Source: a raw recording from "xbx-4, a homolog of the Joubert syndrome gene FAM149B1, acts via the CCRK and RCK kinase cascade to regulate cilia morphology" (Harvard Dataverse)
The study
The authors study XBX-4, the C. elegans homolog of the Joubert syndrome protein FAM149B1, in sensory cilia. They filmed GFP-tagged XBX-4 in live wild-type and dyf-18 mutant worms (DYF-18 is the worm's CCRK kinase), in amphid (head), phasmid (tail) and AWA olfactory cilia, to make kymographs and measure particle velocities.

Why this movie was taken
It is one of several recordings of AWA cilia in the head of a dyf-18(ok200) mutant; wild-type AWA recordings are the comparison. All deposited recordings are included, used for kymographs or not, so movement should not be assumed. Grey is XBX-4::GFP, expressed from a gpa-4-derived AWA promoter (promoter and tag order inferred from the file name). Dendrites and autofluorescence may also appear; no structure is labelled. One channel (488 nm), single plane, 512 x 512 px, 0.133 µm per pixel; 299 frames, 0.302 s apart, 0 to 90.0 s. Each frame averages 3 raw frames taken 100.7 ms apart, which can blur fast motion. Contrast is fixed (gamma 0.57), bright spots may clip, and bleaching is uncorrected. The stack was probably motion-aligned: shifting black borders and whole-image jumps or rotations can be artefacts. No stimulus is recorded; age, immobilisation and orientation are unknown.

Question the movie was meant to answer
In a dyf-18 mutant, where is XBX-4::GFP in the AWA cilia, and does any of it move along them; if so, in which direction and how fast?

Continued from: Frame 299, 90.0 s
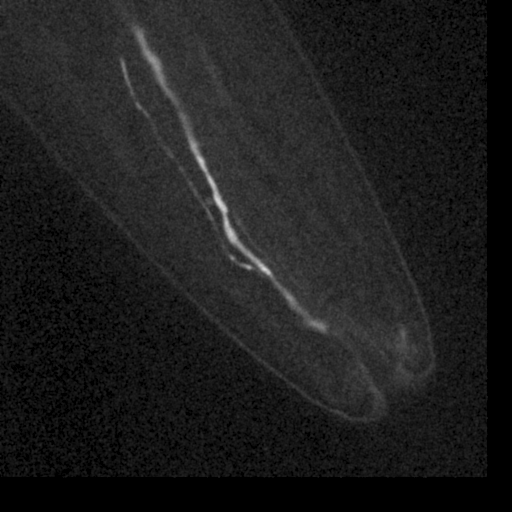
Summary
AWA carries XBX-4 from its dendrite into a swollen main process, probably around the ciliary base. A thin, recurved process, very probably a cilium or ciliary branch, leaves it about 11 µm behind its visible anterior end and runs about 30 µm posteriorly beside the dendrite. XBX-4 travels along it in both directions from the first seconds. Bright loads leave a persistent spot at the start of the hook in pulses (notably 12, 22, 46, 61 and 67 s), move posteriorly and speed up on the way. Most visible loads slow and turn around 26-28 µm along, a few micrometres before the posterior end (for example near 18.5, 37.5 and 50 s), and fainter, faster trains run back to the bend (clearest at 34-47 and 51-62 s). From 75.8 to about 79 s, tilt and alignment jumps prevented tracking; the apparent fork at 78.5 s is a duplicated image. The process then returned to focus without growth. Until 75.5 s the swollen stretch lost about half its signal while the dendrite and anterior end brightened, so slow drift in depth explains much of this, with some bleaching possible.

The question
Largely answered. XBX-4 is in the dendrite, concentrated in the main process and carried along the recurved process. It moves posteriorly, away from the junction, at about 0.6 µm/s over the first micrometres, about 1 µm/s mid-shaft and 1.1-1.3 µm/s farther out, and returns at about 2.5-2.8 µm/s. Slow departure with acceleration, turnaround far out and fast return make the junction the base side, although no base or tip marker confirms it. The forward speeds match kinesin-II and OSM-3 in other worm cilia (PMC3112216); the return is faster than the 1.1-1.7 µm/s reported there (PMC3112216, PMC5331336). No moving loads were seen in the bright main process, where they could be hidden. This movie alone cannot show whether speed or localisation differs from wild type.

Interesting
1. Trains turn around without piling up at the posterior end. Mammalian CCRK supports retrograde trafficking and tip turnaround (PMC8500422), so efficient return without DYF-18 is notable. Confidence in turnaround is high, but wild-type efficiency is unknown. Turnaround times and train sizes in both genotypes, with a dynein-2 marker, would test it.

2. The last 4-5 µm hold steady XBX-4 signal that trains do not visibly enter. The axoneme may end before the membrane does, or this part may lie at another depth. Confidence in the cause is low. A tubulin and a membrane marker in z-stacks would separate these.

3. XBX-4 brightens at the start of the hook just before some large loads leave, and return trains arrive there too. Trains probably assemble at the base, perhaps reusing returned material. Confidence is moderate. Bleaching the junction or the returning trains and timing recovery would tell.

4. The process turns back and runs posteriorly past its junction. An overlong cilium may be deflected by surrounding glia. AWA can also form ectopic branches from its ciliary base when transport is blocked (PMC11593760), but here transport is active. Transition-zone and glial markers in both genotypes would test this.

